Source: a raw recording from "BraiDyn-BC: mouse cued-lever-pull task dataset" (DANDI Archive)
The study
The collection pairs wide-field cortical calcium imaging with behaviour in 25 mice trained over 15 sessions to pull a lever for water after a tone, to ask how cortex-wide activity relates to movement and learning. The same mice were also imaged at rest and, after training, under anaesthesia during sensory stimulation.

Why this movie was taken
It is one excerpt of a sensory session, not chosen for its content. Male mouse VG1-GC#105 (VGluT1-Cre::Ai162, 148 days old), anaesthetised and head-fixed, expresses GCaMP6s in excitatory neurons; signals are population activity through the intact skull, not single cells. Olfactory bulbs top, visual cortex bottom, left hemisphere left. Left panel: blue-excited fluorescence, fixed contrast. Right panel: blue minus violet dF/F (reduces blood-flow signals; some remain on vessels), against each pixel's 25th percentile in the clip, -2.6% (black) to +19.8% (white). 199 frames, 0 to 59.4 s, about 0.3 s apart, each averaging 9 raw frames, so faster changes are blurred. White noise 3.9-4.9 and 41.5-42.5 s; right whisker pad stimulation 12.4-13.4 and 50.8-51.8 s; light flashes to the left eye 31.1-32.1 s. Motion-corrected by the authors; no bleaching correction. No behavioural video; spatial scale not recorded.

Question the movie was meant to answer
Does cortical activity change around each stimulus, where and when, and what happens between stimuli?

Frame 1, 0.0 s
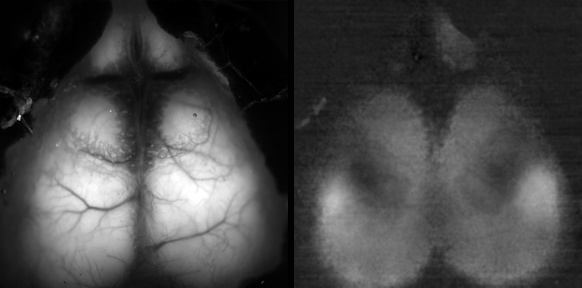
The excitatory neurons of both cortical hemispheres carry GCaMP6s, which brightens when spiking and synaptic input raise their calcium. Each patch of signal pools many cells, including superficial dendrites and axons, seen through the skull. The olfactory bulbs lie in front, followed by frontal and motor cortex, then somatosensory cortex, with visual cortex at the back and auditory cortex at the posterolateral edges. Sensory signals reach these areas through the thalamus. Whisker and visual pathways largely cross, so right whisker and left eye stimuli should favour left barrel and right visual cortex, whereas sound normally engages both auditory cortices. The experiment asks whether the anaesthetised cortex still makes these responses, and what it does unprompted.

The cortex is already active, nearly 4 s before the first noise. Calcium is highest in two roughly mirror-image lateral patches about midway along the hemispheres, more likely in lateral somatosensory cortex than in auditory cortex, which should lie further back. It is moderately raised in frontomedial and posterior cortex, while the more medial somatosensory territory stays low. No listed stimulus explains this, so it is probably spontaneous: under anaesthesia, cortex commonly alternates between synchronised active and quiet periods, and callosal or shared thalamic drive could couple the hemispheres. One frame cannot show whether this activity is rising or fading, and uncorrected bleaching may lift early values slightly.

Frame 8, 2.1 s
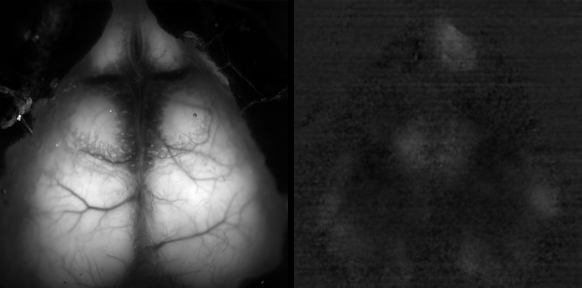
The cortex falls out of its active period into a quiet one. Calcium drops together in frontal, posterior and lateral areas of both hemispheres, mostly within 1.2 s, so the first frame caught an event already fading. Bleaching would not act this fast or end so abruptly. The excitatory neurons probably stopped firing together, as in the silent phase of anaesthetic slow activity. GCaMP6s loses its signal over roughly a second, so spiking probably ended before the glow did. The lateral patches fade last, the right one still faintly visible, perhaps only because they started highest.

Anterolateral frontal and somatosensory cortex does not simply follow: it falls below baseline by 0.9 s, rises weakly on both sides at 1.5 s while medial cortex is still sinking, and is gone by 2.1 s. By then a weak new rise appears on both sides of the midline in medial frontal to motor cortex, stronger on the left. No stimulus has been given, so it is probably the start of another spontaneous event, though one frame cannot show whether it will grow. The right olfactory bulb stays raised throughout, so its signal does not follow the cortical shutdown; bulb activity or residual blood-flow signal could explain that.

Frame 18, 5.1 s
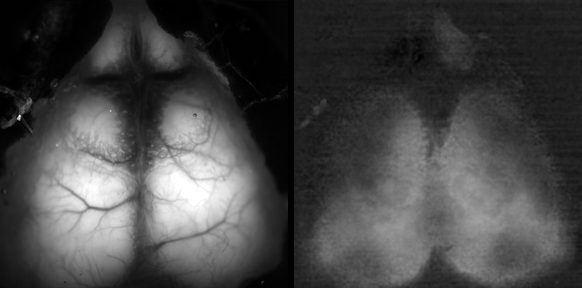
The cortex enters a near-global active state, just after the first white noise. The weak medial frontal rise did not grow but faded by about 3.0 s, so my earlier guess that it was starting a larger event was wrong. From 3.6 s, before the noise begins, a faint rise appears in right lateral cortex. By 3.9 s, as the noise is only starting, anterolateral frontal and somatosensory areas of both hemispheres are already at their peak, more extensively on the right, so this rise is probably internal. It wanes by 4.5 s, when a patch lights up in right posteromedial cortex.

Calcium then climbs in both hemispheres within about 0.6 s, strongest medially and posteriorly, weaker in anterolateral cortex and in a round area of each posterior hemisphere, probably within visual cortex. So fast a spread suggests a synchronised up state, with recurrent and callosal excitation recruiting neighbouring areas.

Noise may have triggered it through the thalamus, but the surge comes over 0.6 s after onset. A faint rise at the right posterolateral edge, about where auditory cortex should lie, begins at 4.2 s, but its left partner appears only with the surge at 4.8 s. A weak auditory response is therefore possible, and spontaneous timing equally so.

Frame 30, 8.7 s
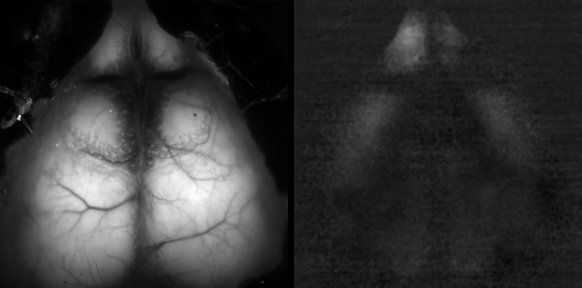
The cortex runs through two up states and then falls quiet, all after the noise has ended. Calcium in medial frontal-motor, midline and posterior cortex is high at 5.7 s, drops by 6.3 s and climbs again by 6.9 s in much the same bilateral pattern. That second event had no stimulus of its own, so recurrent and callosal excitation can probably generate the pattern internally. This favours spontaneous timing for the first event too, though the noise could still have triggered it.

Anterolateral frontal and somatosensory cortex behaves differently. It sinks below its baseline at 6.3-6.9 s, then brightens in both hemispheres by 8.1 s as medial and posterior areas fade, and alone stays raised at 8.7 s. These look like two networks active at different times, although residual blood-flow signal could deepen the dip.

The left olfactory bulb, dark at 5.1 s, rises to exceed the right and stays high as cortex quiets. Its excitatory neurons may be following local or breathing-related input; blood flow remains possible.

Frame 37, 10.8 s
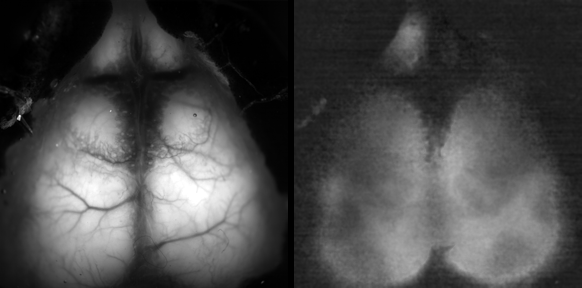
The cortex drops into a deep silent phase, then launches another near-global up state without any listed stimulus: the noise ended over 5 s earlier and whisker stimulation has not begun. This is the clearest evidence yet that the anaesthetised network can generate these events itself.

Anterolateral frontal and somatosensory cortex strengthens slightly at 9.0 s, then fades by 9.6 s, when most of the cortex lies at or below baseline, lowest in frontal-motor areas. Excitatory neurons have probably stopped firing together, though residual blood-flow signal may exaggerate the dip.

At 10.2 s only a faint rise appears in right posterolateral cortex. By 10.5 s medial and posterior cortex is active on both sides, more on the right, and by 10.8 s anterolateral areas and a left posterolateral patch have joined. The right hemisphere may lead, with recurrent and callosal excitation recruiting the rest. A round area in right posterior cortex, probably visual, again stays weaker.

The left olfactory bulb remains high through silence and surge while the right fades, so the bulbs are not following the cortical cycle.

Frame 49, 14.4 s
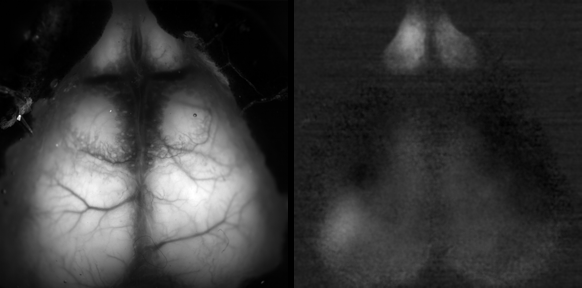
The left cortex now gives the clearest stimulus-related response so far. The earlier up state peaks in frontal cortex at 11.1 s and mostly fades by 12.6 s. Just after right whisker stimulation begins, rises appear in left posterolateral and left medial frontal cortex. By 13.2 s the posterolateral patch is intense, at about 16% against 5% at the matching right site, as expected from the crossed whisker pathway through the thalamus. It is probably posterior barrel cortex, though neighbouring areas may contribute. The frontal site may be whisker motor cortex, which barrel cortex is known to excite.

Medial and posterior cortex of both hemispheres also surges by 13.2 s, so the whisker input probably set off an up state, although spontaneous coincidence cannot be excluded. That surge collapses by 14.4 s, leaving anterolateral areas below baseline, while the left patch fades last. Its higher peak and slow GCaMP6s decay could explain this without continued firing.

The right olfactory bulb rises by 13.8 s as cortex quiets; one such rise cannot be tied to the stimulus.

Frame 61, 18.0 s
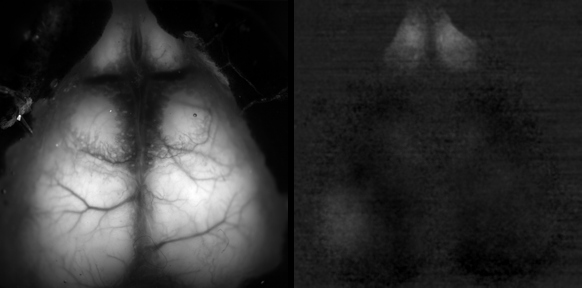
The cortex switches from its medial-posterior up state to the anterolateral network, then falls quiet. As the whisker-period surge dies out, anterolateral frontal and somatosensory cortex dips further at 15.0 s, then climbs in both hemispheres to a peak near 16.2 s while medial and posterior areas sit low. It has mostly faded by 16.8 s. This is the same order as at 6.3-8.7 s, which supports two networks taking turns; a rise and fall this quick fits neuronal firing better than blood flow, though residual blood-flow signal may deepen the dip.

By 17.4 s excitatory neurons are largely silent across cortex. At 18.0 s a patch returns near the left whisker-response site, with faint medial frontal rises and no stimulus. It had disappeared by 16.8 s, so this is new activity, probably spontaneous. The site can therefore activate unprompted, which weakens somewhat the case that the 13.2 s response was purely whisker-driven.

The left olfactory bulb declines gradually until the right matches it, independently of these cortical switches.

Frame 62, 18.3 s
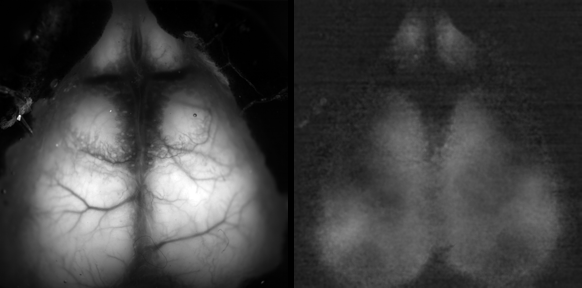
The cortex ignites another up state, with excitatory neurons in both hemispheres raising their calcium together within about 0.3 s. No stimulus is on, and the whisker stimulation ended almost 5 s earlier, so this is probably internally generated. The left posterolateral patch and faint medial frontal rises of 18.0 s now look like its leading edge. The 10.2 s event began on the right instead, so the starting site seems to vary, with recurrent, callosal or shared thalamic drive probably recruiting the rest faster than these averaged frames can resolve.

Medial frontal-motor, midline and posterior cortex join, while anterolateral cortex stays low, again separating the two networks. A round, probably visual area in each posterior hemisphere lags. The left patch now has a right partner of similar strength, unlike at 13.2 s. That contrast restores some support for a whisker contribution to the earlier one-sided response. The olfactory bulbs do not join the surge.

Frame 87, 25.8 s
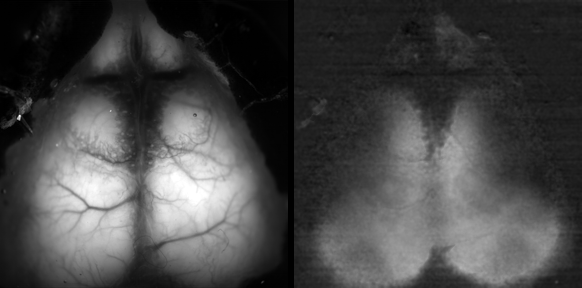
The cortex keeps cycling with no stimulus on, so excitatory networks probably generate this rhythm themselves. The 18.3 s event peaks in anterolateral frontal cortex at 18.9 s, with or just after medial cortex, and fades by about 21 s after a small medial rise at 20.4 s. At 22.2 s medial and posterior areas lie below baseline, probably because their neurons have stopped firing together, while anterolateral frontal and somatosensory cortex switches on in both hemispheres, having been below baseline 0.3 s earlier.

Right posterolateral and frontal cortex join at 22.8 s, and medial and posterior cortex surges by 23.4 s, sparing a patch of probable somatosensory cortex in each hemisphere. The anterolateral network can therefore precede a surge as well as follow one. Activity favours anterolateral cortex again at 24.6 s and returns to medial and posterior areas at 25.8 s. This supports two alternating networks, but their overlap at 18.9 s means they are not strictly exclusive; slow GCaMP6s decay could add to that overlap. Faint vessel outlines at 25.8 s show that some blood-flow signal remains.

The left olfactory bulb sinks below its baseline by 22.2 s while the right stays raised, again apart from the cortical cycle.

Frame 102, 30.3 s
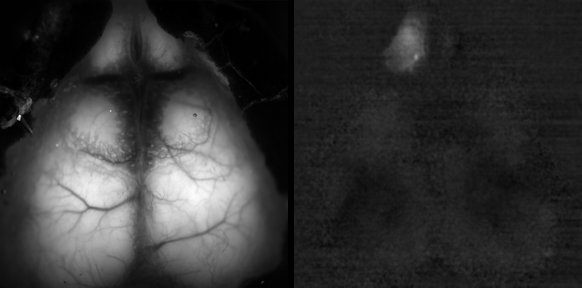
The cortex fires one more unprompted up state and then falls silent, less than a second before the light flashes. The medial and posterior activity of 25.8 s weakens to a low at 27.0 s, with anterolateral cortex near baseline. It is rising again by 27.3 s, and by 27.9 s medial frontal-motor and posterior cortex surge to about 13-14% on both sides, reaching further into right posterolateral cortex (13%) than left (5%) and skirting a probable somatosensory patch. The anterolateral network shows no clear turn between these two surges, so my "taking turns" description was too strict: the medial-posterior network can probably re-ignite itself. It does take a turn afterwards, rising on both sides at 29.7 s as medial and posterior areas fade.

Calcium is near baseline almost everywhere by 30.3 s, with only the faint end of that anterolateral rise left. Excitatory neurons have probably stopped firing together, which leaves a fairly quiet background for judging a visual response.

The left olfactory bulb climbs steadily from 27.3 s to about 6% here while the right rises only briefly, so local or breathing-related input, or residual blood flow, still seems likelier than cortical drive.

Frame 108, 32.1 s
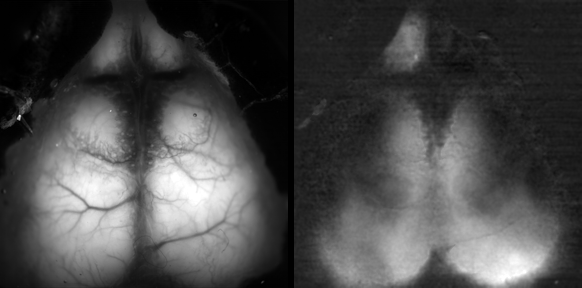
The right visual cortex now gives the most convincing stimulus response so far. Light to the left eye should reach it through the crossed pathway and thalamus, and by 31.5 s, within about 0.4 s of flash onset, its calcium rises broadly, to nearly 7% against 1.4% in left visual cortex. The left posteromedial and midline cortex are weaker. By 31.8 s medial frontal and posterior areas of both hemispheres have joined, and at 32.1 s right visual cortex is still brightest. The round area that lagged in earlier surges now leads on the right but stays relatively weak on the left, which favours visual drive. That drive probably ignited the wider up state through recurrent and callosal excitation, though a due spontaneous event may have contributed. Material outside the brain also brightens faintly, but no more than in earlier surges without light, so scattered brain fluorescence explains it better than stray flash light.

Anterolateral cortex rose weakly at 30.6-30.9 s, before the flashes, and faded as they began, so the background was not fully quiet. The left olfactory bulb stays high throughout.

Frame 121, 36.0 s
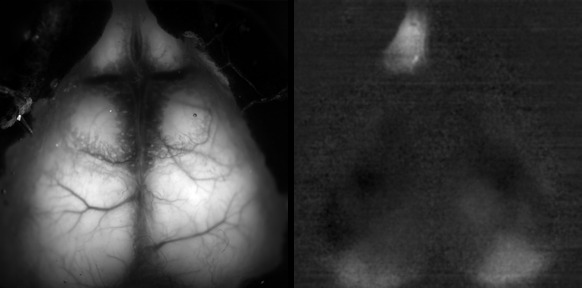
The right visual cortex keeps responding after the flashes end, while the rest of the cortex resumes its own cycle. Its calcium stays at or near the top of the scale from 32.4 s to about 34.5 s, while frontomedial cortex fades by 33.3 s, so slow GCaMP6s decay alone seems too short an explanation. Visual thalamus or recurrent excitation probably sustains firing for about 2 s after the light. From 34.5 s the signal falls with a time constant of about 1.5 s, only slightly slower than after other surges, so what remains at 36.0 s may be mostly indicator decay, with residual blood-flow signal possible. Left visual cortex, especially a posterolateral patch, peaks lower, at 32.7 s, and loses about a third by 33.6 s, so it is not sustained in the same way; callosal or uncrossed input, or light reaching the right eye, could drive it.

A new up state starts in left posteromedial and medial frontal cortex at 33.9 s and engages both hemispheres by 34.5 s, lifting left visual cortex again and perhaps prolonging the right response. Anterolateral cortex, below baseline at 33.3 s, joins it, while a probable somatosensory patch in each hemisphere is spared. All fades by 36.0 s, when a faint right parietal rise appears. The left olfactory bulb stays high.

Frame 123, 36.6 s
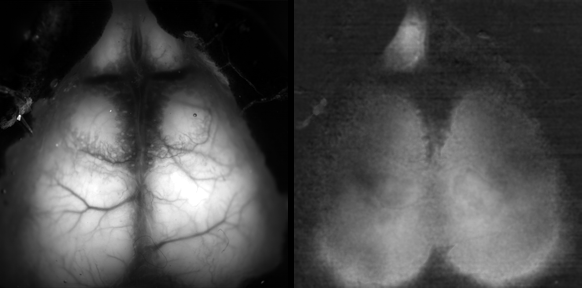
The cortex ignites another near-global up state, about 4.5 s after the flashes ended, so it is probably internally generated. The faint right parietal rise at 36.0 s proves to be its leading edge. By 36.3 s excitatory neurons there are clearly more active, with weaker rises in left posteromedial and medial frontal cortex, and by 36.6 s both hemispheres are engaged. Recurrent and callosal excitation could carry activity outward this way, though shared thalamic drive with a slight right lead would look similar.

The starting site lies in front of the still-raised right visual patch, and that patch barely changes at 36.3 s. Lingering visual activity could have biased the start to the right, but earlier events also began there without light. Left probable somatosensory cortex stays below baseline at 36.3 s and joins late and incompletely, while anterolateral cortex rises only moderately. The visual response is now submerged in the wider event. The left olfactory bulb stays high throughout.

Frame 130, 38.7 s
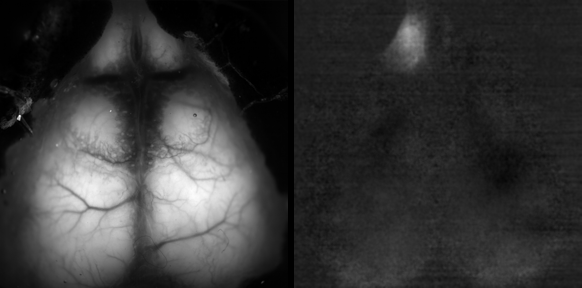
The cortex completes its up state and drops into a silent phase within about 2 s, with no stimulus on. Posterior and posterolateral cortex peaks on both sides at 36.9 s. By 37.2 s it is dimming while medial frontal-motor cortex stays strong, especially on the left, so excitation probably passed forward along the midline network. Anterolateral and somatosensory territory drops out even as the rest is active, so the "near-global" state at 36.6 s lasted only briefly.

Calcium falls almost everywhere by 38.1 s, and excitatory neurons are probably silent together by 38.7 s. Right probable somatosensory cortex sinks deepest, perhaps partly because of a delayed blood-flow signal. Anterolateral cortex takes only a weak turn this time: it rises to about 2% on both sides at 38.1 s and is back at baseline by 38.7 s.

The prolonged right visual excess has gone. The shared shutdown may have ended it, though it was already waning. The left olfactory bulb stays high through the silence, dimming only slightly.

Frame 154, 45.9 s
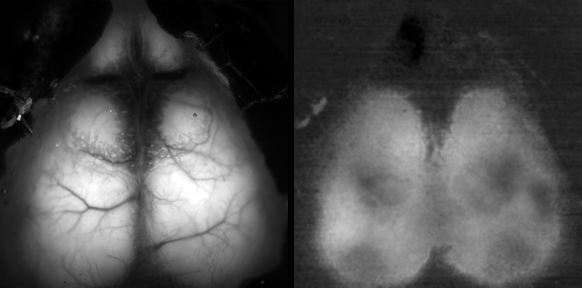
The cortex goes round its cycle again, and the second white noise adds no clear response of its own. Silence deepens by 39.6 s, most strongly in frontal cortex. Anterolateral cortex pulses briefly on both sides at 40.2 s. Calcium then rises in right parietal cortex from 40.8 s and in posteromedial cortex of both hemispheres by 41.1 s, more on the right, about 0.4 s before the noise. This up state therefore probably began internally, which also weakens the case for the first noise as a trigger. During the noise, activity spreads to medial frontal-motor and posterior cortex, with no distinct auditory pair; a weak response could be hidden in it.

Anterolateral cortex takes its turn on both sides at 43.5 s, and excitatory neurons then fall broadly quiet by 44.7 s. By 45.9 s a strong near-global surge has followed, 3.4 s after the noise ended. Recovery from adaptation during the silence probably helped re-ignite it. Probable somatosensory and visual patches remain weaker, while left posterolateral cortex is brightest.

The left olfactory bulb falls steadily to well below baseline, still apart from the cortical cycle.

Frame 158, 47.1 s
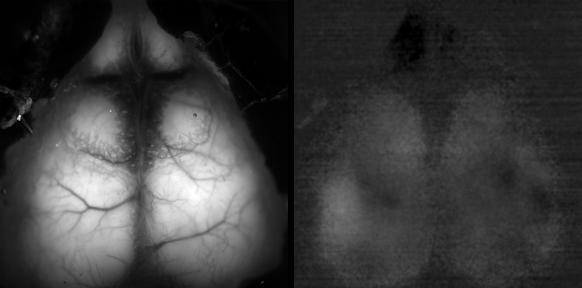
The cortex finishes this up state and shuts down within about 1 s, with no stimulus on. Frontal cortex on both sides and the left posterolateral patch are still brightening at 46.2 s, while posteromedial cortex has already begun to dim. Activity therefore ends later in front, as it did at 36.9-37.2 s, perhaps because excitation passes forward along the midline network. Calcium then falls together in both hemispheres, and by 47.1 s most excitatory neurons have probably stopped firing, with GCaMP6s decay accounting for part of the remaining glow.

The left posterolateral patch fades last and has only a faint right partner. It lies at or near the 13.2 s whisker-response site, so strong left-sided activity can arise there without whisker input, which weakens that response as evidence of sensory drive. Its higher peak could explain the delay without prolonged firing.

The left olfactory bulb stays well below baseline through surge and shutdown, still following its own course.

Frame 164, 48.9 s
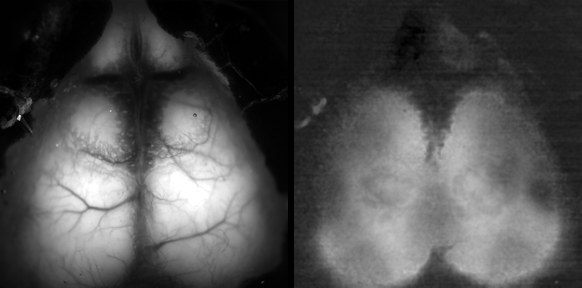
The cortex falls briefly silent, then launches its strongest recent near-global up state, with no stimulus on: the noise ended over 6 s earlier and the whisker stimulation is still 1.9 s away. Most excitatory neurons are quiet by 47.7 s, except for a fading left posterolateral patch and a faint new rise in right parietal cortex. That right site strengthens at 48.0 s, much as it led at 36.0 s, but frontal patches appear on both sides at the same time. The start is therefore multifocal, and shared thalamic drive or long-range cortical connections are as likely as spread from one focus.

Calcium then climbs across both hemispheres by 48.6 s and is still high at 48.9 s. The round, probably visual areas lag and begin to fill in, while right probable somatosensory cortex stays weaker. The left posterolateral patch does not lead.

The left olfactory bulb stays low but recovers slightly. Material outside the brain brightens with this surge, as with the others, so scattered brain fluorescence probably reaches it.

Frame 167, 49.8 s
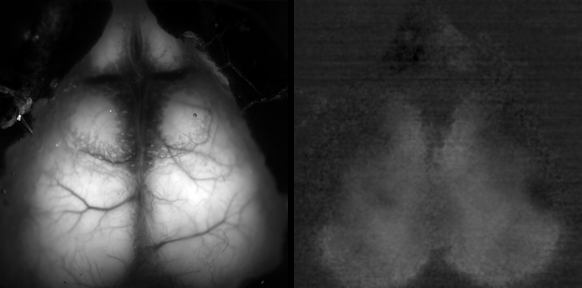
The cortex is shutting down its up state about 1 s before the whisker stimulation, with no stimulus on. Calcium falls in both hemispheres from 49.2 s and is weak by 49.8 s, so most excitatory neurons have probably stopped firing together, perhaps through adaptation or loss of shared thalamic drive. Some of the remaining glow is probably slow GCaMP6s decay.

Anterolateral frontal cortex on both sides and a lateral, probably somatosensory, patch in the right hemisphere drop out early, both at baseline by 49.8 s, while medial frontal-motor and posterior cortex fade more slowly and at a similar pace. Activity does not clearly end last in front this time, so the forward passage I suggested at 36.9-37.2 and 46.2 s is not a fixed rule. The left posterolateral patch has no excess over the right, which is slightly the stronger, so the background for judging the coming right whisker stimulation is fairly symmetrical there but not fully silent.

The left olfactory bulb stays below baseline, again outside the cortical cycle.

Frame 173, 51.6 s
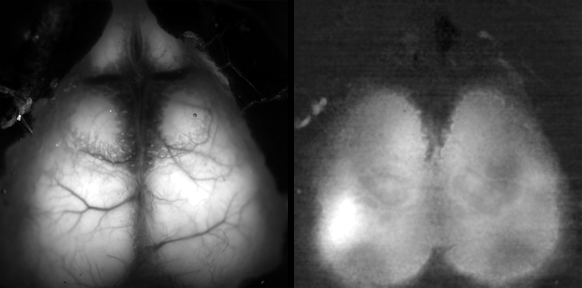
The left cortex repeats its whisker response, now from a nearly silent background. Calcium falls to about 1% or less almost everywhere by 50.7 s, when only a faint anterolateral rise appears on both sides; frame averaging leaves unclear whether it precedes the 50.8 s onset. By 51.0 s the left posterolateral patch is already ahead, at 6% against 2% on the right, as both hemispheres begin to rise. At 51.6 s it reaches the top of the scale with no equal partner on the right, while left medial frontal cortex exceeds the right.

This matches 13.2 s in place, side and probable frontal partner, and in both trials the patch jumps in the first frame or so after onset. An unstimulated patch at the same site was nearly as one-sided at 45.9 s, so the repeated timing is the stronger evidence. Crossed thalamic input probably drives barrel cortex, which may excite whisker motor cortex, and probably ignites the wider up state, though a spontaneous event was also due. Stimulator sound is a less likely cause, because neither noise burst produced this one-sided patch.

The left olfactory bulb recovers toward baseline while the medial right bulb darkens.

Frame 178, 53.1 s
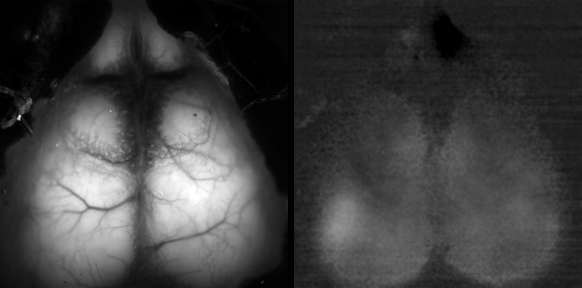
The left cortex brings its whisker response to a peak near the end of the stimulation, then shuts down along with the wider up state. At 51.9 s the probable barrel patch is broadest and left medial frontal cortex brightest, consistent with continued thalamic drive and barrel-to-motor excitation. Right posterolateral cortex also strengthens, to about 14%, but stays below the left patch, which exceeds the top of the scale; callosal input or the general up state could raise it.

Calcium falls in both hemispheres from 52.2 s and is down to about a third of its peak by 53.1 s. Anterolateral cortex drops early, and the left patch, still at 9%, fades last from its much higher peak, so slow GCaMP6s decay could explain its remaining glow. This matches the 13.2-14.4 s course and, unlike the visual response, shows no plateau after the stimulus. Loss of whisker drive may end the response, but spontaneous up states collapse just as quickly, so adaptation or network shutdown could suffice.

The medial right olfactory bulb sinks further as the left stays slightly raised; reduced local activity or residual blood-flow signal could explain it.

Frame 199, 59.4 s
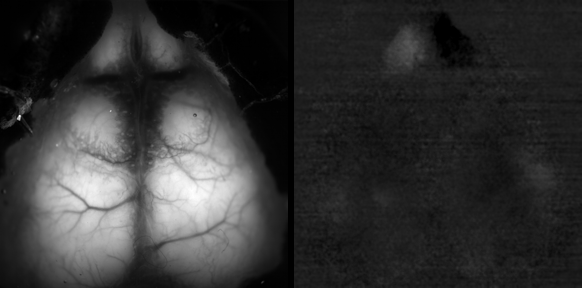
The cortex, freed of stimuli, goes once more round its own cycle. As the whisker-period up state ends, anterolateral frontal and somatosensory cortex rises on both sides by 54.0 s, peaks nearly symmetrically at 54.3 s, and is still raised at 55.2 s while medial frontal cortex sinks. The same order followed the first whisker stimulation, so it may be a common sequel to up states, though not an obligatory one. The left whisker patch outlasts that up state but fades steadily to about 1% by 55.2 s.

By 56.4 s excitatory neurons are probably silent together, with medial frontal cortex lowest, perhaps deepened by residual blood-flow signal. Anterolateral cortex switches on first at 57.0 s, and a near-global surge follows by 57.3 s, sparing a right, probably somatosensory patch that largely fills by 57.9 s. A right lateral patch then stands out without stimulation, so one-sidedness alone does not prove sensory drive; the whisker evidence rests on repeated place and timing. By 59.4 s cortex is near baseline, with faint signal left there.

The left olfactory bulb rises and stays high through silence and surge while the medial right bulb remains dark, still apart from the cortical cycle.

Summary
The anaesthetised cortex behaves as a coupled network whose excitatory neurons repeatedly become active together and then fall quiet, with GCaMP6s blurring each shutdown. Up states recur about every 2-6 s (for example 6.9, 10.8, 18.3, 23.4, 36.6, 45.9, 48.6 and 57.3 s), mostly without a stimulus. They engage medial frontal-motor and posterior cortex in both hemispheres, probably through recurrent, callosal and shared thalamic drive. Their starting sites vary, though right parietal cortex often leads (4.8, 36.0, 40.8 s), and shutdown takes about 1-2 s, probably through adaptation or loss of shared drive. Anterolateral frontal and somatosensory cortex has its own timing: it often activates after an up state (8.1, 16.2, 29.7, 43.5, 54.3 s) and also just before one (3.9, 22.5, 40.2, 57.0 s).

Sensory input adds local activity to this cycle. Right whisker stimulation drives a left, probably barrel, patch and medial frontal cortex (13.2, 51.6 s). Left-eye flashes drive right visual cortex from 31.5 s to about 34.5 s, after which its signal decays. Both probably helped ignite wider up states. The olfactory bulbs change independently of cortex.

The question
The movie answers partly. The whisker response is well supported: the left posterolateral patch jumps just after onset in both trials, to 16% at 13.2 s and beyond the scale at 51.6-51.9 s. A patch at the same site at 45.9 s, without stimulation, was nearly as one-sided, so place alone is not proof; the repeated timing matters. The visual response is convincing in place, timing and persistence; no other moment gives right visual cortex a comparable sudden lead, but it rests on one trial here. In two other anaesthetised mice of the collection, right visual cortex also briefly led after left-eye flashes, weakly in some trials, while whisker responses were less clear. Neither noise burst gives a distinct auditory response: a faint right posterolateral rise at 4.2 s is uncertain, and the second up state began before its noise. Between stimuli, cortex is never quiet for long, so averaging many trials, sorted by cortical state, is needed.

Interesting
1. The two olfactory bulbs change slowly and independently of each other and of cortex: right higher at 0.0 s, left high at 32.1 s, left low at 47.1 s, left high and medial right low at 59.4 s. In clips of two other anaesthetised mice, and of this mouse awake, the bulbs rise and fall together. Uneven nasal airflow could drive the split, as could blood flow. The pattern is clear; its cause is uncertain. Test by recording airflow through each nostril, closing one, and examining the violet channel.

2. Anterolateral cortex rises about 2-3 s after both whisker-period up states, while medial cortex is low. This could be rebound or a second network; its rises just before other up states favour a second network. I am moderately sure of the order, but not of a whisker link, since it also occurs spontaneously. Test by aligning many events with and without stimuli, with electrode recordings in both areas.

3. The visual response holds near the top of the scale for about 2 s after the light, whereas the whisker signal starts falling within about half a second of its stimulus. Sustained thalamic or retinal drive is possible, and a second up state from 33.9 s may have prolonged it. Confidence is low from one flash trial. Test with repeated flashes, recording spikes in visual thalamus and cortex.

